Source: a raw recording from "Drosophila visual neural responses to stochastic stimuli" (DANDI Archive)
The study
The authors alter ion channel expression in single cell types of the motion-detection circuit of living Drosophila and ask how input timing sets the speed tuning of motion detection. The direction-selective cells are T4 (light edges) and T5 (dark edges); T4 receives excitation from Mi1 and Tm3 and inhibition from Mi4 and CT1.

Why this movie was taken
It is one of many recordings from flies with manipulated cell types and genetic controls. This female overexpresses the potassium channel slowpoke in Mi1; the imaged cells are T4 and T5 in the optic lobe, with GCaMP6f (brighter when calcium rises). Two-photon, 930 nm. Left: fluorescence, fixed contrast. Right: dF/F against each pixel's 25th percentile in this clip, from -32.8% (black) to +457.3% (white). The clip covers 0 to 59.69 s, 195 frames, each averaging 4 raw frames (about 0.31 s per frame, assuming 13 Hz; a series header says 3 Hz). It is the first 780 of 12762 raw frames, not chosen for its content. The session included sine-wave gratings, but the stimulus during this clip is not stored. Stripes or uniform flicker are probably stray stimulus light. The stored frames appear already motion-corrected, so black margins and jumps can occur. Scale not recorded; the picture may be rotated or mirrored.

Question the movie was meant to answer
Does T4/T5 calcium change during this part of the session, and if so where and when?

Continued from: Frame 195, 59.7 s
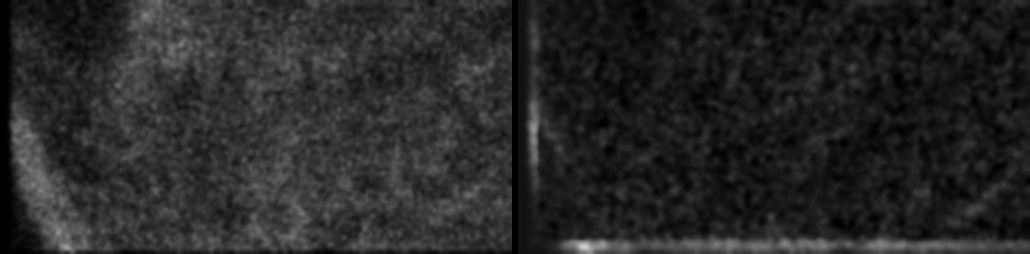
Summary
T4 and T5 compare light signals from neighbouring points in space. T4 (light edges) combines Mi1 and Tm3 excitation with Mi4 and CT1 inhibition; T5 (dark edges) has other inputs. Extra slowpoke should help repolarise Mi1 and could alter the timing of its drive to T4; T5 should be less directly affected.

T4/T5 calcium stayed near rest until about 9 s, apart from a small field-wide transient at 0.3 s. Scattered groups then rose, and four sweeps of neighbouring terminals followed, probably in the lobula plate: two from the gap border outward (11.4 to 13.5 s and 23.7 to 26.2 s) and two from the far field edge to the gap border (33.2 to 35.4 s and 45.8 to 47.7 s). The wedge rose strongly in the first and third sweeps (to about 190% and 110% above baseline) and little or not at all in the second and fourth. One compact cluster stayed active for several seconds after the second sweep and from about 36 to 45 s. Calcium then returned to rest, apart from faint neurites at 58.5 to 59.4 s. Four other flies, three of them genetic controls, were active at much the same times, so the bouts are probably stimulus-driven.

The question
Largely answered for where and when. Calcium changes locally and repeatedly. It is near rest at 0.0 s and high in a strip of boutons at 12.9 s, in a cluster and an advancing front at 25.2 s, in an oblique row beside that strip at 33.8 to 34.2 s and 45.8 to 46.5 s, at the gap border at 11.4, 23.7, 35.4 and 47.7 s, and in a compact cluster plus the group across the neuropil at 42.5 s. The bright dF/F along the image margins at 42.5 and 59.7 s is movement, and the small, even rise between bouts is probably mostly stray screen light, because the dark gap shows it too. The wedge's rises at 12.0 and 35.1 s are most likely calcium. The stimulus record, layer labels and slowpoke's effect are missing; the similar sequence in controls means these bouts alone do not reveal the manipulation.

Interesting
1. The wedge joins only alternate sweeps, in this fly and in four others. The background rises around the first and third sweeps and falls around the second and fourth. Light edges driving T4, whose dendrites lie in medulla layer 10 (PMC7069908), then dark edges driving T5, would explain both (fairly confident in the alternation, moderate for the cause). Test: align to the stimulus log and image flies labelled in T4 or T5 only.

2. Sweeps in opposite directions use parallel strips that overlap little, while sweeps in the same direction overlap by about half. A reversed stimulus driving adjacent lobula plate layers is likely (moderate). Test: label the layers, map receptive fields and present each direction alone.

3. The cluster at 23.4 to 29 s and 36 to 45 s is probably the same terminals (fairly confident). It outlasts the sweeps, and flares elsewhere at 38.8 and 41.8 s follow brief tissue jerks. Sustained input, intrinsic activity or the fly's own movement could contribute (low). Test: image in darkness while tracking behaviour, with and without the manipulation.

